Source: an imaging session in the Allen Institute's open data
# A mouse that answers with its legs: inhibitory neurons of visual cortex in a stop-and-go task

Judged by its licks, this mouse noticed fewer than a third of the image changes it was trained to report. Its legs tell a different story. It ran hard for most of the hour, and when the picture changed it usually came to a halt, whether or not it went on to earn the water.

That habit shapes what the inhibitory neurons of its primary visual cortex (V1) do. They answer a new image with a burst, before the legs slow. Then, as the animal stops, most of them lose activity. The burst follows the picture and the fall follows the body. Because the mouse sometimes stopped without a change, and sometimes ran through one, the two can be told apart.

## The circuit and the experiment

Cortical inhibition comes from several families of cells. Parvalbumin (PV) cells inhibit the cell bodies of excitatory neurons, and somatostatin (SST) cells inhibit their dendrites. Cells containing vasoactive intestinal peptide (VIP) are concentrated in the upper layers, and they and SST cells inhibit each other. Layer 1 has further types of its own. Here all families carried the same calcium indicator, jGCaMP8s, so any family name given to a group below is a guess.

Two-photon imaging followed 687 cell bodies in a column 400 µm wide, at eight depths from 39 to 382 µm, about 9.5 times a second. Two planes lay only 6 µm apart, and the 94 cells seen in both count once. Activity is given as percent change in fluorescence. Each cell's signal is only partly corrected for glow from the surrounding mesh of fibres, the neuropil. A "strict" count is what remains when that surrounding signal is subtracted in full.

The mouse, a seven-month-old male, watched the eight natural images of its training set. One image flashed for 250 ms every 750 ms until another replaced it. A lick within about 700 ms of the change earned water and counted as a hit. Occasionally a flash was omitted. Five minutes of blank grey screen came before and after the hour-long task.

## 1. The mouse braked on about half of its misses

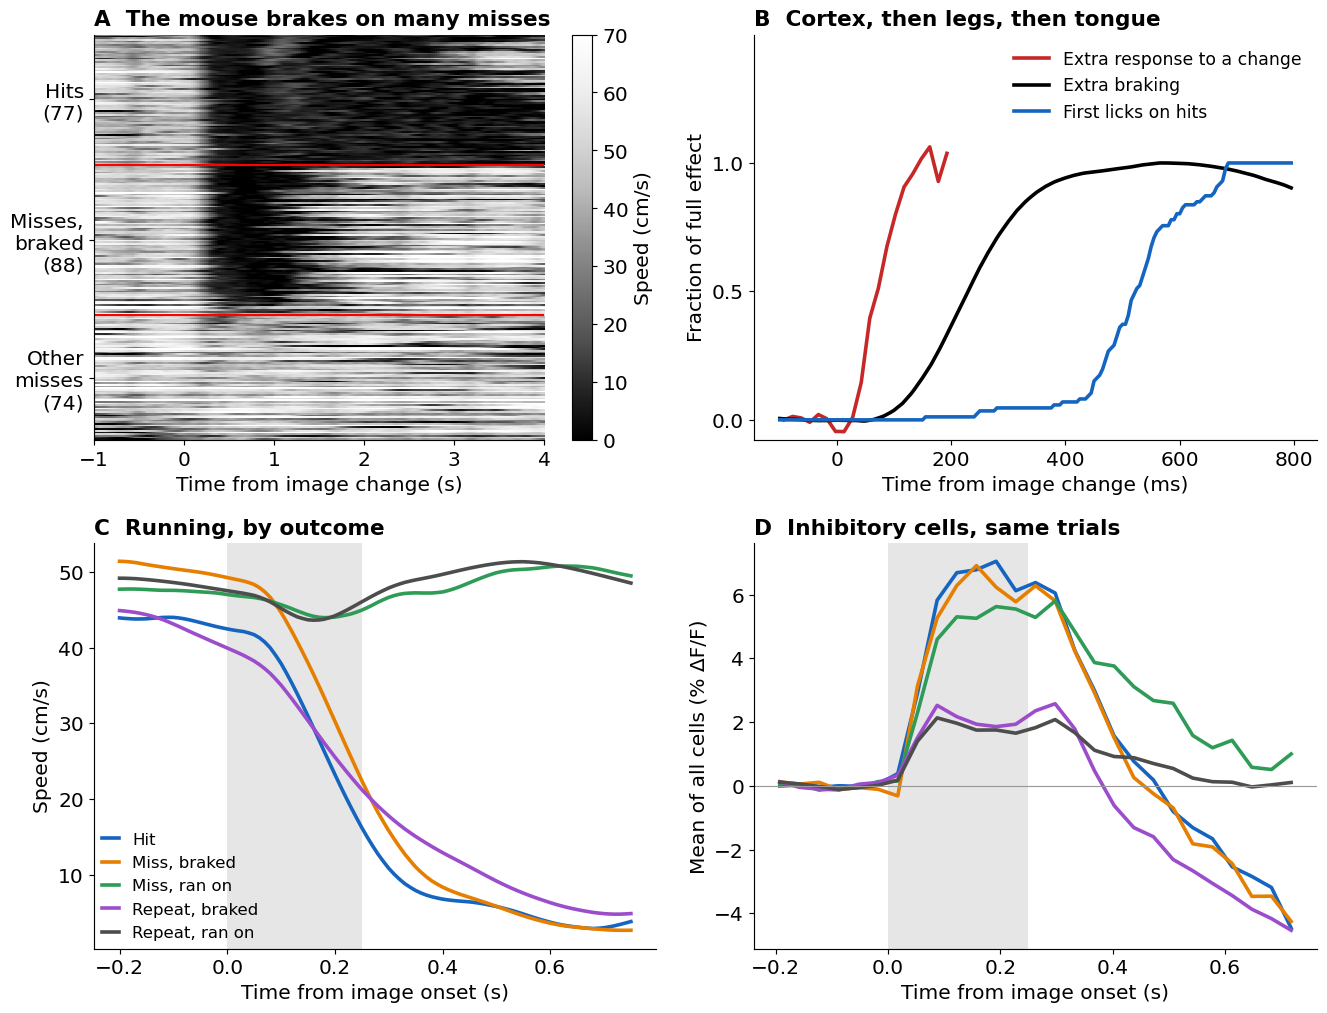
The mouse ran for 88% of the task, at a median of 39 cm/s. It licked in time for 86 of 277 changes (31%) and for 5% of repeated images.

On 239 changes it was running faster than 20 cm/s. It braked, meaning that it lost more than half its speed, on 69% of these, against 10% of repeats. Guessing from elapsed time does not explain this, since repeats late in a sequence drew braking only 13% of the time. The act was nearly all or none. Speed typically fell from 47 to 3 cm/s and had halved by 220 ms.

Braking accompanied all 77 hits made from a run, and also 88 of the 162 misses (panel A). On 42 of those misses a lick came too late. On the other 46 no lick was registered within 1.5 s.

The likely explanation is that this mouse has learned a sequence: stop, then lick. Its successful licks came at a median of 523 ms, leaving little slack before the deadline. Many of its misses were probably failures to finish an action it had already begun.

## 2. The inhibitory burst comes before the brake

A repeated image raised the average cell's signal by 1.8%. A changed image raised it by 5.8%. The change response was the larger in 580 cells (84%; strict count 38%) and the smaller in only two. It lasted a single flash: when the mouse ran on, the second showing of the new image already drew an ordinary response.

The extra response reached half its size about 65 ms after the change. Running speed first departed from its usual course at about 105 ms, and the extra braking was half complete at 230 ms (panel B). Among 131 strongly responding cells, most reached half their peak between 50 and 125 ms. Their order was fairly repeatable across separate trials (rank correlation 0.64) but bore no consistent relation to depth, so no sweep through the layers was visible.

The burst is not a by-product of stopping (panels C and D). It measured 6.4% on hits, 6.1% on braked misses and 5.2% on the 56 misses that the mouse ran straight through. When the mouse braked for a mere repeat, the response was only 2.1%. Few of these false alarms can therefore have come from the inhibitory population mistaking a repeat for a change.

The probable source is adaptation. Inputs carrying the repeated image weaken, a new image arrives through rested ones, and interneurons that pool many inputs report the difference. In other work, a model built on depressing synapses reproduced both neural adaptation and mouse behaviour in this task (Hu et al., 2021, PLoS Computational Biology).

## 3. The burst shrank in one long lapse, but not in two shorter ones

About 20 minutes into the task, the mouse began an 11-minute stretch in which it let 62 changes pass without earning a reward. It kept running at 52 cm/s, much as before and after. It still braked for 43% of changes, against 76% in the rest of the session.

During this lapse the change response fell from 6.2% to 4.6%. The response to repeats also fell by a quarter, which suggests a general loss of gain. Both recovered when the mouse resumed work, so fading of the indicator is not the cause. Yet in two later unrewarded stretches, of four and five minutes, the burst stayed at 6.0% over 43 changes. A lapse does not require a weak burst.

Burst size also bore some relation to single decisions. For the same image, it was 1.9 ± 0.4 percentage points larger when the mouse braked than when it ran on. Outside the long lapse that gap narrowed to about one point. In the first 105 ms, before the legs responded, it was then too small or too noisy to detect (0.2 ± 0.4). Part of the link between burst and behaviour may therefore reflect a slow state, perhaps arousal, that acts on both.

## 4. Three images reach the cortex but often fail to stop the mouse

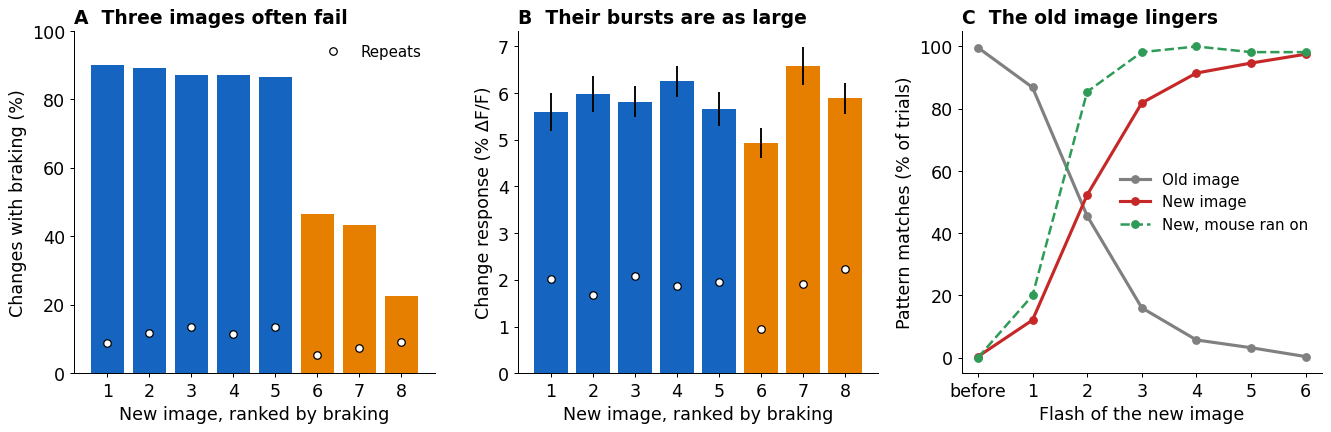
Whether the mouse braked depended strongly on which image arrived. Five images each stopped it on 87–90% of changes. The other three did so on 46%, 43% and 23% (panel A). The same three ranked last in both halves of the task, although the mouse did better on them in the second.

The inhibitory cells showed no matching weakness (panel B). The burst averaged 5.9% for the five effective images and 5.8% for the three poor ones. A readout of the population, tested on held-out trials and allowed 5% false alarms, caught 83% of changes in each group. The image that the mouse ignored most often evoked a burst of ordinary size.

This argues against the simplest rule, in which the mouse stops whenever total inhibitory activity in this patch crosses a threshold. It does not clear V1 entirely. The poor images' bursts looked less like the responses those same images evoked as repeats: that resemblance identified the new image on 54% of changes, against 83% for the effective five. The most ignored image, however, was identified as well as some effective ones. One guess is that downstream circuits weight some image patterns more than others. Another is that the mouse relies on a part of the screen that this small patch does not see.

## 5. The last image lingers, probably as leftover calcium

The cells also carried a standing pattern, some high and some low, that depended on which image was being repeated. Image identity affected the level of 96% of cells, though usually modestly. In the median cell it explained 19% of the variation from one sequence of repeats to the next.

Together the cells identified a well-established image on 99% of held-out flashes, where chance is 12.5%. They did almost as well in the grey gaps between flashes (98%). Late in an omission, about a second after any picture had been visible, they still gave the right answer 71% of the time. Strict neuropil subtraction barely changed the results for gaps and omissions.

This pattern gave way slowly (panel C of the figure above). Over the first flash of a new image and the gap after it, the pattern still matched the old image on 87% of changes. The new image won on 52% of second flashes and 82% of third flashes. The handover was quicker when the mouse ran on, reaching 85% by the second flash. The new image was not absent from the first flash, however. The burst riding on top of the old pattern identified it about 70% of the time.

It is tempting to see here the memory that the task requires. The duller explanation is more likely: calcium clears slowly from interneurons, and the indicator sums their recent firing. Discounting a half-second decay cut accuracy late in an omission to 33%. Firing estimated from the fluorescence matched the new image on 79% of first flashes, and the old on only 8%. The cells' calcium retains the previous image for a second or more, but their spikes need not.

## 6. Stopping lowers activity in most cells

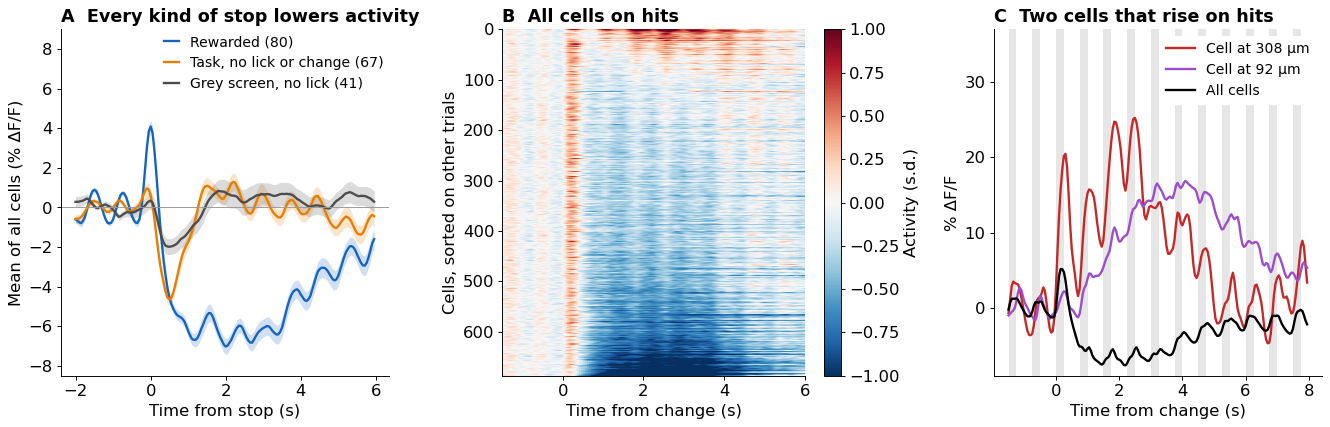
The mouse stopped about 400 times during the task. Across 322 unrewarded stops, 623 cells lost activity (91%; strict count 64%). At arbitrarily shifted times, no more than seven cells appeared to do so. Fluorescence followed speed by about 0.2 s, but slow calcium could supply most of that delay, so the fall may either report the stop or accompany the command for it.

This fall accounts for the early difference between trial outcomes. About 0.65 s after image onset, activity lay 3.2% below its starting level on hits and 3.5% below on braked misses. It lay 3.1% below when the mouse braked for a repeat without licking. On misses that the mouse ran through, it was 0.9% above. What looks like a signature of success at this moment is a signature of stopping.

Movement of the brain is an unlikely cause. A shift in focus should brighten some cells and dim others, depending on which side of the plane they lie. Instead, cells in the two closely spaced planes dimmed whichever plane showed them better, and the two views agreed (correlation 0.88).

Context mattered (panel A). Brief stops with no lick and no image change lowered activity by an average of 3.2% during the task. Equally brief stops in front of a blank screen lowered it by 1.6%. Other work shows that running raises the activity of VIP, SST and PV cells alike during visual stimulation, while SST cells largely lose this effect in darkness (Pakan et al., 2016, eLife). Stopping probably withdraws both a direct state signal and part of the visual drive.

While the mouse drank, the fall deepened to 6.6% and lasted several seconds (panel B). Stillness may not explain all of it, since 14 long unrewarded stops gave only 2.5%. In other work, reward activates most VIP cells across the cortex during early learning (Szadai et al., 2022, eLife). In this trained runner, only 53 cells (8%) rose during drinking. Any wider reward signal may have been buried by the stop.

About half of these exceptions lay in the top 100 µm, which held 29% of the cells, but that bias nearly vanished under strict subtraction. Two individuals stand out (panel C). One, at 308 µm, kept pulsing with each flash on a raised baseline and rose on 91% of hits. Another, at 92 µm, barely followed the flashes and swelled slowly to a 16% peak four seconds after the change. Such cells need not encode reward, because responses to drinking closely tracked responses to unrewarded stops across the population (correlation 0.88). Interneuron subtypes are known to differ systematically in how they follow brain state (Bugeon et al., 2022, Nature), and these may be types that favour stillness.

## 7. A missing flash lifts many cells in the upper layers

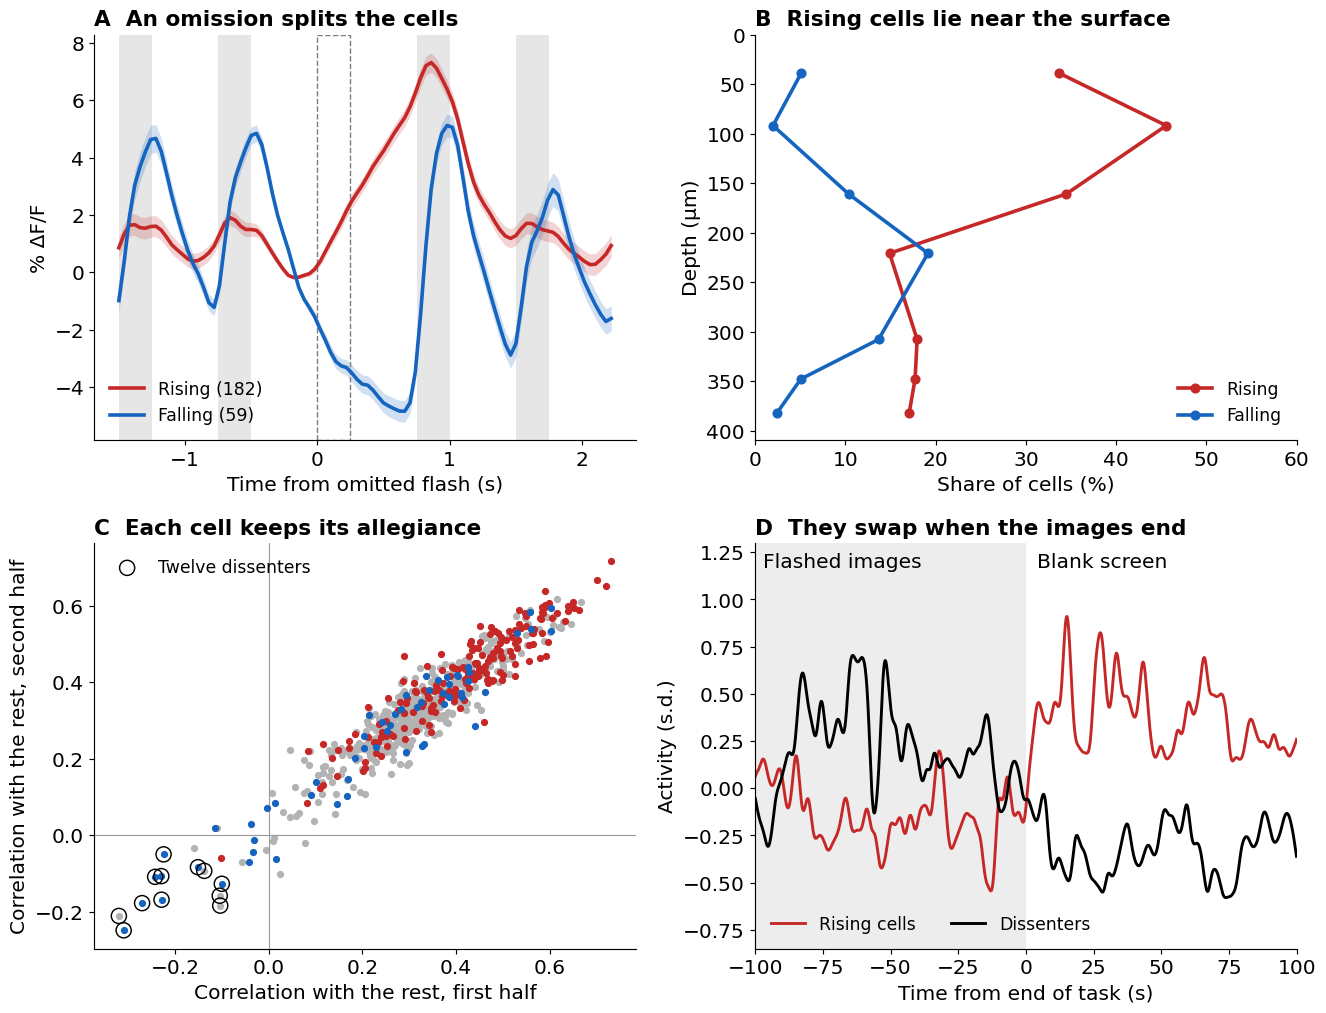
Stopping pushed most cells the same way, but the 190 omitted flashes divided them (panel A). By strict count, 182 cells (26%) climbed steadily until the next image arrived, while 59 (9%) sank. Running speed barely changed over this interval, from 33 to 31 cm/s, although the returning image then drew braking a third of the time.

The two groups favoured different depths (panel B). Rising cells made up 40% of those in the top 100 µm and 18% of those below 300 µm. Falling cells were most common at 221 µm, where they made up 19%.

The rising cells resemble VIP cells, which are known to ramp up when a familiar image is omitted (Garrett et al., 2020, eLife). They need not be signalling surprise. Their climb began just before the missing flash was due and continued smoothly through it. Moreover, 83% of them were more active during the minutes of blank screen, when no flash was due, than during the task. Only 12% of the falling cells were, and about half of the rest.

The simplest reading is that each flash holds the rising cells down, possibly by way of the falling cells, and an omission gives them longer to recover. Spike recordings in this task likewise show ramps that pass uninterrupted through the omission (Nitzan and Buzsáki, 2025, Science Advances).

## 8. Nearly all cells drift together, and twelve dissent

Beyond the effects of images, running and licking, the cells shared a fluctuation that waxed and waned over a few seconds. It accounted for 13% of their remaining slow variance (7% under strict subtraction), whereas the next largest shared pattern accounted for 2%. It spanned the whole column. Close neighbours correlated at 0.13, and cells more than 300 µm apart at 0.10.

In all, 662 cells moved with the rest. How closely each did so was a stable trait, correlating at 0.95 between the two halves of the task (panel C above). Cells that rose during omissions were among the most tightly coupled.

Twelve cells moved weakly against the tide, with a median correlation of −0.16 compared with +0.33 for the others. This held up out of sample: of 16 such cells picked from the first half alone, 14 stayed negative in the second. Ten of the twelve lay between 164 and 308 µm. Image identity explained about twice as much of their activity as it did in other cells (42% against 19%). Eight fell during omissions, and eleven were quieter during the blank screen. When the task ended, they and the rising cells traded places within seconds (panel D).

They could be SST cells, driven by images and inhibited by VIP cells whenever arousal rises. Two observations call for caution. Their opposition disappeared on the blank screen, so it may need visual drive to show itself. Also, without neuropil correction they were merely uncorrelated with the population, although the tissue around them followed it closely. Their independence is firmer than their opposition.

## What this adds up to

In this one mouse, the inhibitory cells of V1 that responded largely agreed about two things: that the picture had changed, and that the body had stopped. They differed over which picture was showing and over what to do when there was none. The change signal was present even when the animal did nothing, so much of what separated a hit from a miss probably lay beyond these cells.

Excitatory neurons were not recorded. The fall in inhibition at each stop may simply match a fall in excitation, and need not mean that the cortex was released. No pupil measurements were available, so arousal remains an inference. The braking may be this animal's own habit. But where a mouse has such a habit, its licks understate what it sees, and its hits differ from its misses in the legs as well as in the decision.

